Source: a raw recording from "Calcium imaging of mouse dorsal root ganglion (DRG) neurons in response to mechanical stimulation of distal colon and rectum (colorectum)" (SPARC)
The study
The authors image whole DRGs, ex vivo and still connected to the colorectum, to find which sensory neurons respond to mechanical and chemical stimulation of the gut and where they lie.

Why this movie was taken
It is one of many routine recordings, not chosen for what it shows. T12 ganglion, male, 20.1 weeks, saline group. VGLUT2 sensory neurons express the calcium sensor GCaMP6f (brighter when calcium rises); widefield. The stimulus, read from the file name, is mucosal shear (fluid flow along the colorectal lining); onset times are not recorded. Only a small share of the neurons serve the colon. Left: fluorescence as deposited, reduced in size. Right: same field, aligned, each spot's rise over baseline relative to its surroundings (black none, white 13%), lightly smoothed in space and time; changes shared by the whole field are hidden, and focus shifts, movement or debris can also light up. Rings or crescents when the tissue shifts are probably dust on the optics. 174 frames, 0 to 30.2 s, one in 19 of 3300 kept, so brief events can be missed. Scale not recorded; the record's pixel size and frame rate do not fit this file.

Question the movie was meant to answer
Do any neurons in this ganglion change their calcium signal during the recording, and if so which, when and for how long?

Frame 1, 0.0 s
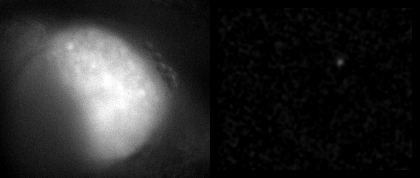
This T12 dorsal root ganglion holds the cell bodies of sensory neurons, each with one axon branch to the periphery and another to the spinal cord. It is still connected to the colorectum, so endings there can fire when flow shears the mucosa. Spikes travel along the axon and, on reaching or invading the soma, open voltage-gated calcium channels. GCaMP6f in the VGLUT2 neurons reports that entry as a rapid brightening, then a slower decay as calcium is pumped out and buffered. Somata do not relay the message by synapses, so each acts as a readout of its own axon. Few T12 neurons serve the colon, so sparse responses are expected.

At the start the ganglion is mostly quiet. Its resting glow comes from many stacked GCaMP-expressing neurons blurred together by widefield imaging, and the few brighter somata probably have more sensor, higher resting calcium or better focus, which is not activity in itself. One compact, roughly soma-sized spot near the ganglion's outer margin is already modestly above baseline. It is probably a neuron with raised calcium, from ongoing firing or an earlier event still decaying. With stimulus onset unknown, a single frame cannot tie it to shear or exclude a local focus shift.

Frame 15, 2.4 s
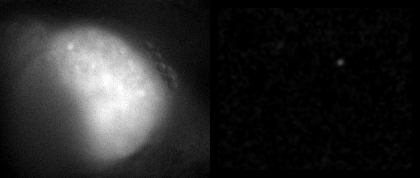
One neuron near the ganglion's outer margin is firing in separate bouts, while its neighbours show no clear response. Its calcium does not sit level: the GCaMP6f signal sinks from about 4% to 2.5% by 0.5 s, climbs to about 5% near 1.0 s, dips, climbs again to about 6% near 1.75 s, and is already back to about 3.6% at 2.4 s. Each climb probably marks a fresh group of spikes opening voltage-gated calcium channels, and each dip the pumps and buffers clearing calcium between groups. The tail of one earlier event could not rise again. Individual spikes would blur together at this sampling.

These ups and downs also argue against a steady focus offset relative to the baseline, since the signal stays compact and the tissue around it does not change with it. The brighter soma near the opposite end of this margin shows only a faint signal that comes and goes near the noise, too weak to call activity. Nothing yet links the active neuron to shear: its firing could be spontaneous, or flow may already be on.

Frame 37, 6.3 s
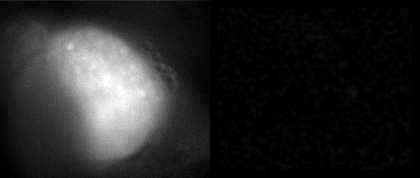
The active neuron near the outer margin has probably stopped firing, and its calcium is returning to baseline. The fall that began after its last bout near 1.75 s continues in place without another rise: its GCaMP6f signal halves between 2.4 and 3.3 s, with a time constant of roughly 1 s, then tails off near 1% around 5 s and approaches the noise by 6.3 s. A fast early fall with a slow tail is expected once spikes no longer open calcium channels: membrane pumps, exchangers and organelle uptake then clear the calcium, while the sensor's own unbinding adds some lag.

Slow local focus drift could also dim it but is unlikely, since neighbouring somata keep their position and sharpness. The neuron's firing therefore lasted until about 1.75 s, with its start before the record. Whether shear ended, the ending adapted or spontaneous firing stopped is unknown. A bright marginal soma begins to brighten faintly from about 6 s, to about 1% at 6.3 s, too early to judge.

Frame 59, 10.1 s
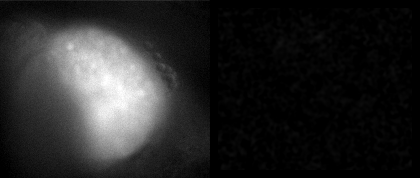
A second neuron, the bright soma on the outer margin, probably had a small rise in calcium, now over. The faint patch at 6.3 s was the foot of this rise: the signal builds through 7.0 s, peaks near 7.7 s at only about 2%, is down to about a third by 8.4 s and lingers near the noise after that. The rise takes about 1.7 s and the main fall under 1 s. That shape does not suit one brief burst, which should jump and then decay; low-rate or accelerating spikes, each adding a little calcium until firing stops, would fit better.

A fainter patch a short way deeper, probably another soma, brightens with it from about 6.5 s and fades more slowly. A slight local focus shift could brighten both, but the tissue immediately around the bright soma stays level, so calcium is the better reading. The shared timing could mean common drive or chance, and the companion remains tentative. The first neuron is back near baseline, and by 10.1 s no neuron is clearly active.

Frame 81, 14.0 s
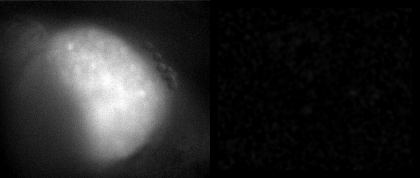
A third neuron, deep in the ganglion toward its inner flank, probably fired a short run of spikes and has now cleared most of the calcium. Its GCaMP6f signal creeps up from about 10.3 s, steepens after 10.8 s, peaks at about 2% near 11.8 s, and halves by about 12.9 s, leaving only a trace at 14.0 s. There is a single rounded peak. The fall has a time constant of roughly 1 s, much like that of the first neuron, so both cells probably clear calcium at a similar rate once spikes stop. The gradual rise of over a second suggests several spikes adding up. The signal is small and broader than the first neuron's, as expected for a soma below the focal plane whose light is blurred and diluted by overlapping cells.

Nearby somata do not brighten with it, which argues against a focus shift. The bright marginal soma shows a faint patch again at 14.0 s, and a weak signal is emerging at the ganglion's edge beside it; neither is yet convincing. So far the neurons have mostly fired at different times, so no common shear onset is evident.

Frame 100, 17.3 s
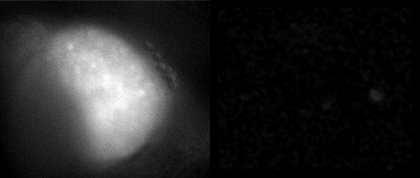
Several separate neurons become active within about two seconds. The strongest lies at the ganglion's outer edge, beside the bright marginal soma. Its GCaMP6f signal emerges near 14.1 s, peaks at about 2.3% near 15.7 s and is already down to about 1.7% at 17.3 s. That decline is far slower than the roughly 1 s clearance of the first and deep neurons, so firing probably continues at a falling rate, although slower clearance is possible.

A neuron in the upper part of the ganglion joins at about 15.2 s. It rises to nearly 2% within about 0.4 s, halves by about 16.1 s and keeps a slight residue near 0.8%, as expected for a few spikes with perhaps sparse firing after them. The deep third neuron gives a second, smaller rise near 15.7 s, about 1%, and a weak patch below the upper neuron swells around 15 s.

The bright soma dims slightly near 16 s, and the tissue neither shifts nor brightens along the rest of the edge, so movement does not explain these signals easily. The edge cell lies apart from the earlier marginal responders and is probably a different neuron. Its broad signal suggests a soma out of focus. The near-coincidence could reflect a shared drive, such as flow or a gut contraction, or chance; the onsets still differ by over a second.

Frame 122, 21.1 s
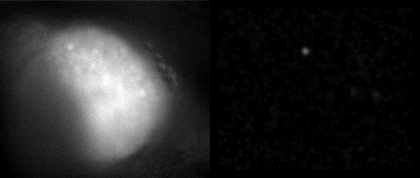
The upper neuron, set in from the outer margin, has started firing again, much more strongly than in its small event near 15.3 s. Since then its GCaMP6f signal had kept a slight residue of about 0.7%, so sparse spikes may have continued. It is still at that level at 19.9 s, edges up from about 20.2 s and leaps to about 5% by 21.0 s. That steep rise suits a burst of spikes opening voltage-gated calcium channels. The signal is compact and matches a soma now emerging in the raw fluorescence, and the cells around it do not brighten, so a focus shift is unlikely. Its decay is not yet visible.

The edge neuron has gone on losing calcium, from about 1.7% at 17.3 s to about 0.9%. This is several times slower than the third neuron's decay, so its firing probably tapered off rather than stopped abruptly, perhaps through adaptation; slow clearance could look similar. The bright soma beside it begins to rise faintly from about 20.8 s, to about 1%. The opposite trends of the upper and edge neurons do not suggest a shared shear onset here.

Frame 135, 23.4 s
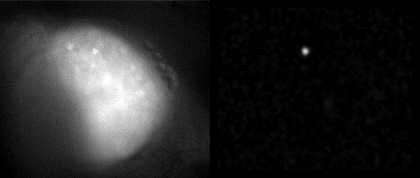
The upper neuron is still accumulating calcium, so I now favour a sustained spike train over a short burst. Its GCaMP6f signal climbs without a real dip from roughly 5% at 21.1 s to about 10 to 11% at 23.4 s, the strongest rise so far, and the soma now stands out in the raw fluorescence. A brief burst should have peaked and begun to decay by now. The climb is uneven: fast to about 22 s, nearly flat around 22.5 s, then steeper again. Firing probably slackened and picked up again, adding calcium faster than pumps and buffers remove it; release from internal stores could also contribute.

Tissue around the soma does not brighten beyond its own halo, which argues against a focus shift. The edge neuron has faded to near the noise, completing its slow decline. The bright soma beside it shows two small rises, about 1.5% near 21.5 and 22.5 s, each gone within a second. Like its rise near 7.7 s, they probably reflect a few spikes. One neuron is therefore strongly active and another weakly, with no evidence yet tying either to shear.

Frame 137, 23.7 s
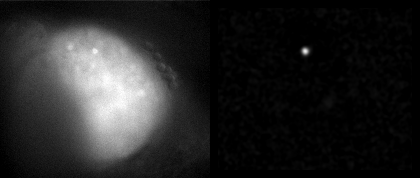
The upper neuron is still gaining calcium, so its spike train is probably continuing and may be quickening. Its GCaMP6f signal rises by about 1% of baseline in these 0.3 s, to about 12% at its peak, in line with the renewed steepening just before. Channel entry therefore still exceeds extrusion, and there is no plateau or decay yet, although so short an interval says little about the firing rate itself, and sensor lag could hide a very recent stop.

In the raw fluorescence the whole soma brightens in a compact, fixed disc, with no reliable difference between its centre and its surroundings. This supports a real neuron in focus rather than drifting debris, though the image is too coarse to separate cytoplasm from nucleus. A diffuse, very faint patch deep in the middle of the ganglion is too weak to call, and no second neuron has clearly joined.

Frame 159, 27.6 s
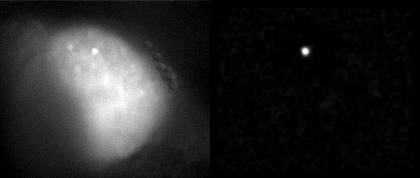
The upper neuron has loaded still more calcium and then held it, so it has probably kept firing through most of the interval. Its GCaMP6f signal climbs steeply from about 12% at 23.7 s and reaches at least 13%, the top of the display range, by about 24.3 s. The core then exceeds what can be displayed, but the dimmer fringe of the same soma keeps brightening until about 26.4 s and is nearly level to 27.6 s. Channel entry thus probably came close to balance with extrusion about 6 s after the strong onset.

This is the strongest response so far and, at over 7 s, about as long as the edge neuron's much weaker one. Sustained drive at a slowly adapting ending could explain it, as could spontaneous firing, store release or slow clearance of a large calcium load. No other neuron clearly joins; the bright marginal soma shows only brief, weak patches near 24 and 26 s. A focus shift would be expected to change other somata too.

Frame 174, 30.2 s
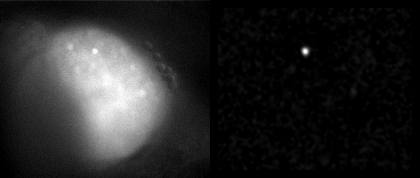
The upper neuron still has strongly raised calcium when the record ends, about 10 s after its strong onset, but it is now clearly losing some. The core of its GCaMP6f signal stays near the display ceiling of 13%, which masks the change. The dimmer fringe of the same soma falls from about 28.5 s and ends roughly a quarter to a third below its 26 to 27 s peak, and the raw core dims too. Had firing stopped at 28.5 s, clearance as fast as in the first and deep neurons would have removed most of the signal by now. Slowing spikes, or slower clearance of a large calcium load, would fit better; recovery is not recorded.

The bright marginal soma makes another small rise, to about 1.6% at 29.7 to 30 s, and a soma in the middle of the ganglion brightens to about 1% near 28 s; the second is too weak to be sure of. Overall, a few neurons were active, one of them strongly and for long, mostly in turn but with several joining around 14 to 16 s. That could be a shear response in a sparse colonic population or spontaneous firing; without stimulus times, the movie cannot distinguish them.

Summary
Sensory neurons in this ganglion fire when their peripheral endings are driven. Spikes reaching the soma open calcium channels, GCaMP6f brightens, and clearance dims it again. Most neurons showed no detectable change. One neuron near the outer margin was already raised at 0 s, rose again near 1.0 and 1.75 s, then decayed with a time constant of about 1 s and a weak tail to about 6 s. The bright marginal soma rose about 2% near 7.7 s, with smaller rises later. A deep neuron gave a rounded transient from about 10.3 to 14 s and a smaller one near 15.7 s. An edge neuron appeared near 14.1 s, peaked at 15.7 s and declined slowly until about 23 s. An upper neuron gave a small event near 15.3 s, fired strongly from about 20.3 s, passed 13% by 24.3 s, peaked near 26 to 27 s and was falling, but still high, at 30.2 s. Repeated firing is the likely cause, but spikes were not recorded.

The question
Yes: some neurons change their calcium, so the movie answers the question, except for the cause. The upper neuron is convincing: compact, matched to a soma in the raw fluorescence, briefly active at 15.2 to 16 s and strongly from about 20.3 s to beyond the end. The first neuron (before 0 s to about 6 s) is also convincing, with its onset missed. The edge neuron (14 to 23 s) is probable: one compact source, with no measurable tissue shift. The deep neuron (10.3 to 14 s, again near 15.7 s) is probable but weak. The bright marginal soma is probable but small: it changes while the tissue around it stays level. Patches near 15 s below the upper neuron and near 28 s in mid-ganglion are tentative. Durations depend on an uncertain frame rate, and the link to shear is untested.

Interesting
1. The upper neuron loads calcium for about 6 s and then falls slowly, whereas the first and deep neurons clear with time constants near 1 s. In another recording of this ganglion, probably under distension, the upper neuron shows no such rise. Colorectal afferents that answer shear but not distension are classed as mucosal (PMC6513768), so it may be one; one recording of each cannot show it. Repeated, time-stamped shear and distension would test it, and blocking store release would show whether stores prolong the signal.

2. The edge, upper and deep neurons all rise between about 14 and 16 s, although other events are staggered. A shared drive, such as flow starting or a gut contraction, or chance could explain it. The timing is moderately sure; its cause is a guess. Gut pressure records, no-flow controls and cutting the nerve to the colorectum would test it.

3. The bright marginal soma fluctuates irregularly, with rises near 7.7, 14, 21.5, 22.5, 26 and 30 s and no steady period. In the other recording it is the most active cell, so it may fire spontaneously or answer more than one stimulus. Confidence is moderate that it is active and low about why. Analysing all 3300 frames, then blocking spikes with lidocaine, would test it.

